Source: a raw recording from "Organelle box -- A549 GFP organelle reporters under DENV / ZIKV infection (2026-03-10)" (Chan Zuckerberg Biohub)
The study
Live A549 human lung adenocarcinoma cells, each well carrying one GFP-tagged marker (NPM1, H2BC21, ACTB, SLC3A2 or G3BP1), were imaged in 3D every 6 h on a spinning-disk confocal in two uninfected wells, a Dengue-virus well and a Zika-virus well. The collection records organelle reporters alongside label-free phase under infection.

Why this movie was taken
It is one of 16 Zika fields with this marker (well D4); Dengue (C4) and uninfected (A4, B4) fields share its layout and fixed contrast. Left panel: GFP-tagged SLC3A2, a plasma membrane marker, as the archive's maximum projection, which may not span the cells' whole depth; gamma 0.7, and the brightest parts can saturate. Right panel: one plane of phase reconstructed from brightfield. Scale 0.353 µm per pixel. Four frames at 0, 6, 12 and 18 h after the first frame; filming began a few hours after virus was added, exact delay and dose not given. No channel reports which cells are infected. Cells can move, divide or detach unseen between frames. Bleaching, drift and focus are uncorrected. Fields of one well may overlap and are not independent replicates. The field was not chosen for what it shows and may be uneventful.

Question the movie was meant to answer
Do the SLC3A2 signal, cell shape, cell number or phase appearance change over 18 h in a Zika-exposed well, and does any change differ from that in uninfected wells?

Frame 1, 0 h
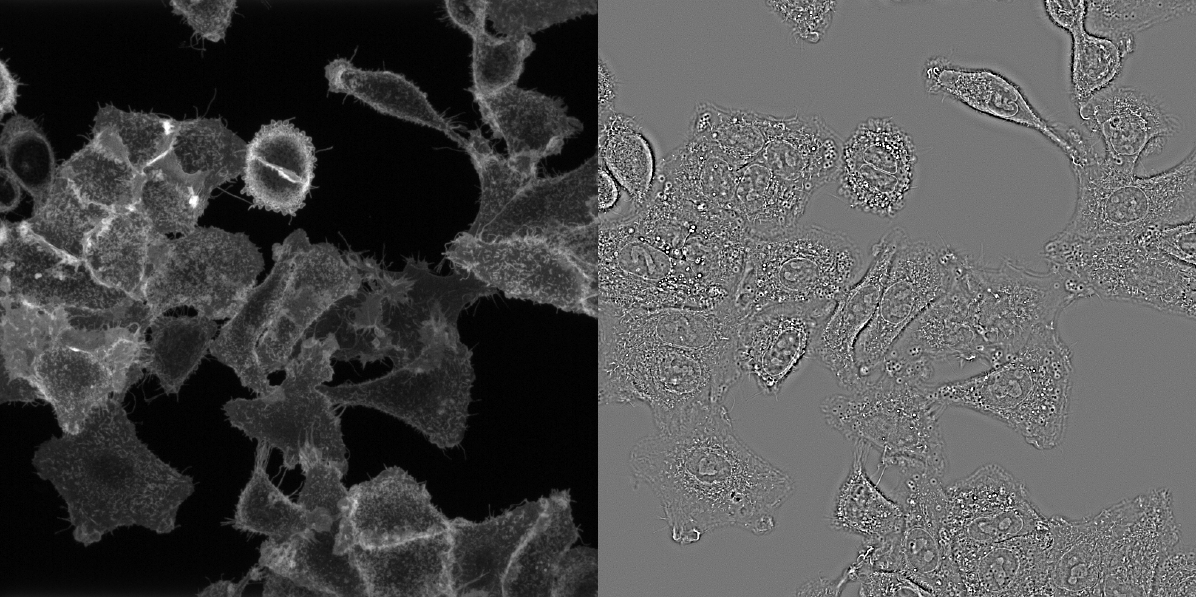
These are A549 lung epithelial cells carrying GFP-tagged SLC3A2 (CD98hc), the single-pass glycoprotein that escorts amino-acid transporters such as LAT1 to the plasma membrane and associates with β1 integrins. It is made in the ER, so its surface level depends on synthesis, secretory traffic and endocytic turnover. Zika is known to translate and replicate on ER membranes; the experiment asks whether exposure alters this marker, cell shape, cell number or phase texture.

For now most cells are adherent and well spread in loose islands, covering about 60% of the field. SLC3A2 outlines their margins and thin protrusions, filopodia or retraction fibres, and speckles their surfaces, probably on microvilli and small folds. It is brightest along contacts, where two membranes meet and stand edge-on, so this need not mean enrichment. Signal differs between neighbours, perhaps from unequal expression or cell height: one thin, dim, nearly smooth cell layer lies partly beneath speckled neighbours. Phase shows nuclei with nucleoli and granular cytoplasm, without widespread rounding.

One compact rounded body with a scalloped, microvillus-like or blebbed border is crossed by a straight SLC3A2-rich partition. Phase shows an outlined nucleus pressed against each side, so these are probably two cells past mitosis, perhaps recent daughters, rather than one deeply folded cell. Dim, domed cells at the island's edge could be rounding, loosely attached or stressed, or simply too tall for the projection. Nothing here identifies infection, and this is already hours after virus addition.

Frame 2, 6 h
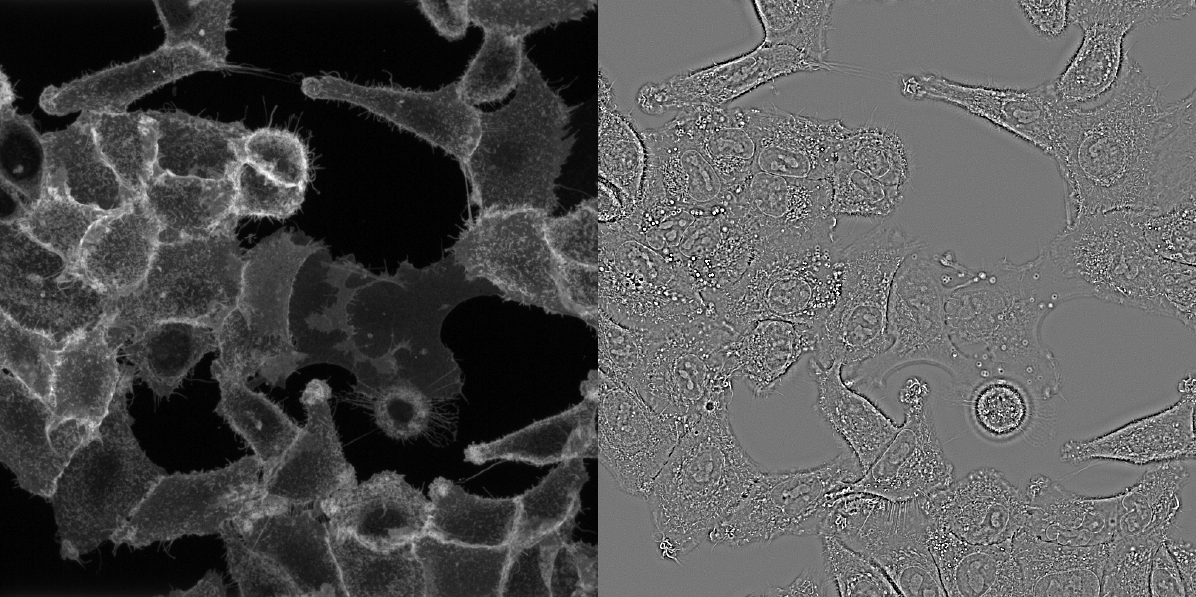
The cells have kept migrating, spreading and tightening their contacts, and now cover about 70% of the field, with SLC3A2 still mainly marking the surface and its mean level over the cells unchanged. The partitioned body is flatter and joined to the island, with a nucleus still visible on each side of the partition. If it is the same pair, six hours without separating makes ordinary late cytokinesis unlikely and points to two cells that stay attached, although they remain compact.

Near where a spread cell lay earlier, a cell has rounded up on radiating SLC3A2-positive retraction fibres, which keep it tied to its former footprint. Mitotic rounding is likely, but no chromosomes are resolved and early detachment would also fit.

Beside it, the dim cell layer is now more exposed and forms broad, smooth sheets with nuclei still visible in phase. Their patchy brighter areas are probably overlapping membranes. Above the island, an elongated cell has appeared, with thin fibres reaching toward a neighbour, as migrating or recently separated cells can have.

Rounding remains isolated and there is no field-wide loss of marker or cells, so nothing here needs Zika to explain it.

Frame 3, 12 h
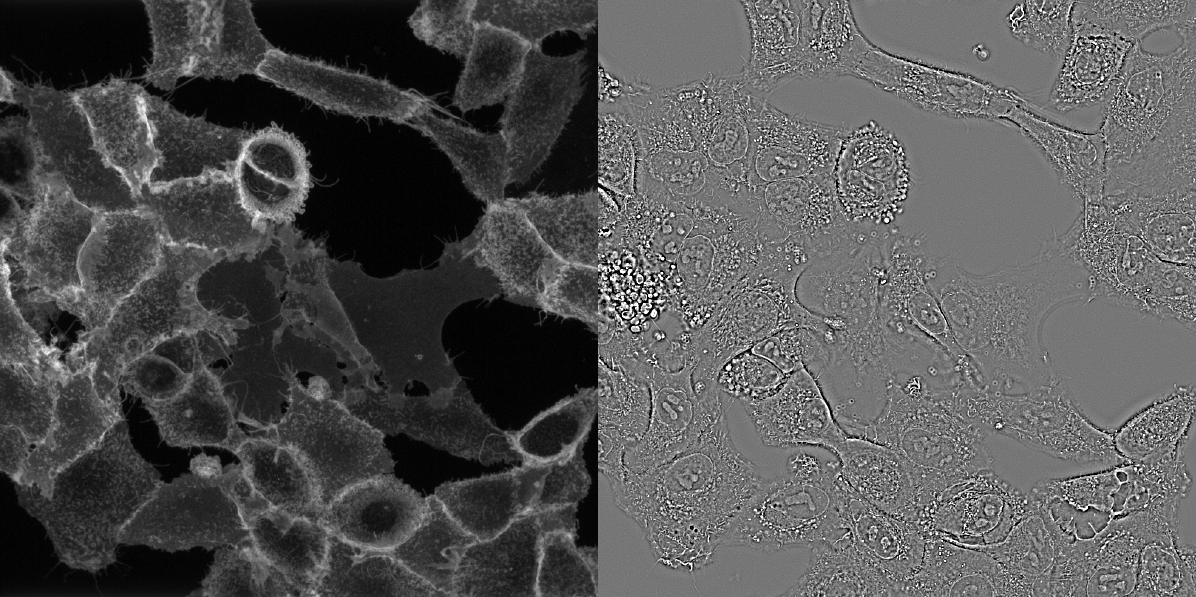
The islands are remodelling into a more continuous layer, now about 77% of the field, and stress appears at two places. At one side of the main island, phase shows a dense cluster of refractile globules nearly 30 µm across, absent at 6 h, beside a small opening in the SLC3A2 layer bordered by bright, ragged membrane. Apoptotic fragmentation is likely, though extreme vacuolation is possible. In the lower island a second change is new: clear, scalloped pockets, the largest about 25 µm long, lie along the border of a cell whose SLC3A2 outline is intact. They could be large vacuoles or fluid caught where the cell has pulled back from its neighbour. Zika is known to cause apoptosis and ER-derived vacuoles in some cells (PMC6971992), but nothing here marks these cells as infected.

The dim cells have spread into the neighbouring gap, with thin fibres from brighter cells crossing them. The rounded cell is no longer recognisable; a spread cell lies nearby, so re-spreading, division or detachment all remain possible. Above, elongated cells now bridge the islands.

The compact pair has rounded further and regained its scalloped border but keeps its partition, so it is probably a persistent doublet, with the cause of its re-rounding unclear. Most other cells keep their SLC3A2 outlines.

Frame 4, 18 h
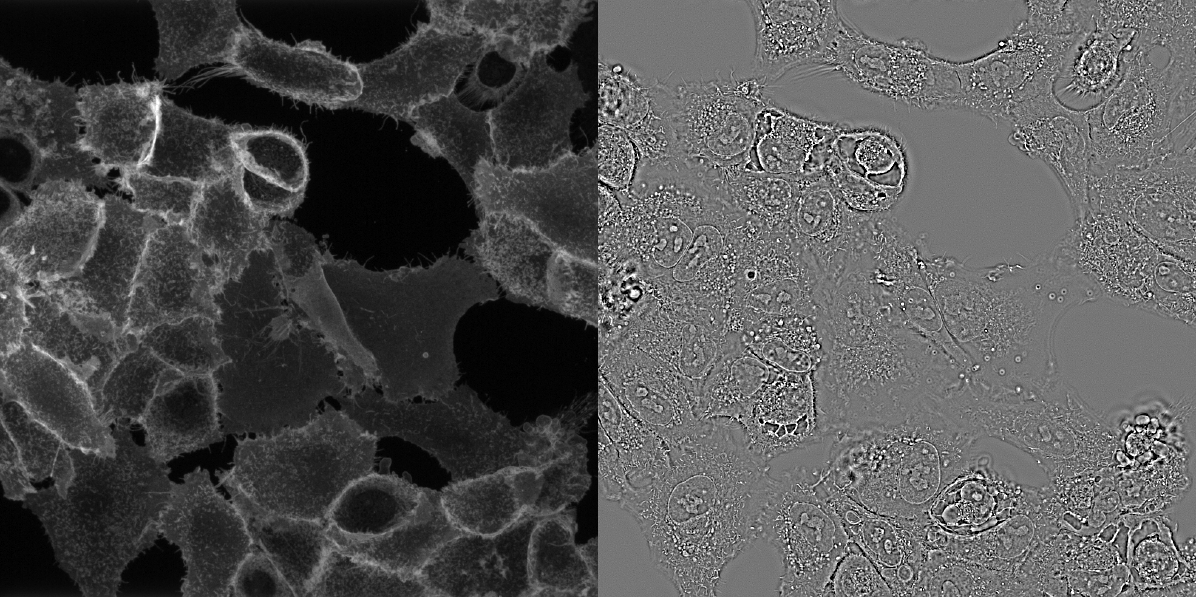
The island is closing over the site of the probable cell death while other cells become stressed or die. Where the refractile globules lay, most are gone, with a smaller cluster left at the field's edge, and neighbours' SLC3A2-marked membranes now nearly fill the opening. Spreading, debris shedding and perhaps engulfment could each contribute. In the lower island a globular mass, its blebs thinly outlined by SLC3A2, now sits where a smooth, compact cell lay, probably a second death.

Clear, vacuole-like pockets have spread from one site to at least five cells, several beside an outlined nucleus. The doublet is among them: it has lost its scalloped border but keeps its partition, and in one half clear pockets surround a granular body about 14 µm wide. That body has no SLC3A2 rim of its own, so it is more likely the cell's nucleus and condensed cytoplasm beside vacuoles than a second, swallowed cell. Zika can cause such vacuolation (PMC6971992), but so can other stress.

In another island, a body rounded in phase sits over an SLC3A2-poor hole crossed by fibres, fitting mitotic rounding or detachment above the projection.

The dim sheets persist and most cells keep their outlines, but mean SLC3A2 signal over the cells has dropped by roughly a tenth since 12 h. Lower synthesis, flatter cells or bleaching could each explain this, so damage is no longer a single-cell event, yet its cause is not shown.

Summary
SLC3A2 is made in the ER and carried to the surface, where it partners amino-acid transporters and integrins, so its GFP signal traces membrane as cells spread, touch and retract. At 0 h, A549 cells formed loose islands, with SLC3A2 brightest along contacts and speckled over the surface, and a dim, smooth cell layer lay among them. By 6 h they had spread and tightened contacts, while one cell had rounded on retraction fibres. By 12 h elongated cells bridged the islands and the dim sheets had spread, but a cluster of refractile globules marked a probable dying cell and clear pockets opened along another cell's border. By 18 h neighbours had nearly filled the first opening, a second blebbed mass had appeared, and at least five cells held clear pockets. A compact doublet, with a nucleus on each side of its partition at 0 h, was probably the same pair throughout. Spreading dominated, with damage rising from 12 h. Divisions may have occurred between frames, but none was clearly seen.

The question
Largely answered for phase, partly for the rest; four uninfected fields from two wells and a second field of the same Zika well were compared. Phase changes most clearly. Coarse, high-contrast texture rises from 1.3% to 4.8% of the cell-covered area here and from 1.8% to 3.7% in the second Zika field, but falls from 1.4–3.3% to 0.3–0.7% in the uninfected fields. Refractile globule clusters like those here also appear at 12 and 18 h in the second Zika field, and none was seen in the uninfected fields. This fits a cytopathic effect; in A549 cells infected at about one infectious unit per cell, rounding and loss of adhesion began near 24 h (PMC9431523). Infection is unmarked and only one Zika well was compared, so a well effect is not excluded.

SLC3A2 keeps its surface pattern, but its mean level over the cells falls by about 15% in this field by 18 h, while the uninfected fields stay level or rise by up to about 17%. The second Zika field rises by about 7%, so the fall is not a consistent response. Spreading, bridging and isolated rounding occur in uninfected fields too. Coverage grows from 59% to 80%, much as in the uninfected fields (gains of 21 to 31 points). Nuclei visible in phase rise from roughly three dozen to more than four dozen, an approximate count by eye that cannot separate division from migration.

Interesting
1. Clear pockets go from none obvious at 0 h to one main site at 12 h and at least five cells at 18 h. The second Zika field has a crescent-shaped pocket around a rounded body at 18 h; no comparable large pockets were seen in the uninfected fields. They could be swollen ER, as reported for Zika (PMC6971992), endolysosomes, or fluid trapped between cells. Confidence is moderate that they go with the Zika well, low on their origin. ER and LAMP1 markers, extracellular dextran and viral antigen would discriminate.

2. The partitioned doublet persists at all four times. Compact pairs also last 18 h in an uninfected field, so persistence alone is not a viral effect. At 18 h a granular body lies among clear pockets in one half, without an SLC3A2 rim. Vacuolation is therefore favoured over entosis, in which one cell is internalised by another, although the projection may miss membrane. Frequent 3D imaging with nuclear and membrane dyes would test it.

3. The dim sheets are already present at 0 h and lack most of the surface speckle. Dim, flat cells also occur in uninfected fields, though those examined are more speckled, so Zika is not needed to explain them. They may express less SLC3A2, or be very flat with few microvilli. Comparing GFP with a membrane dye and cell height would separate these.

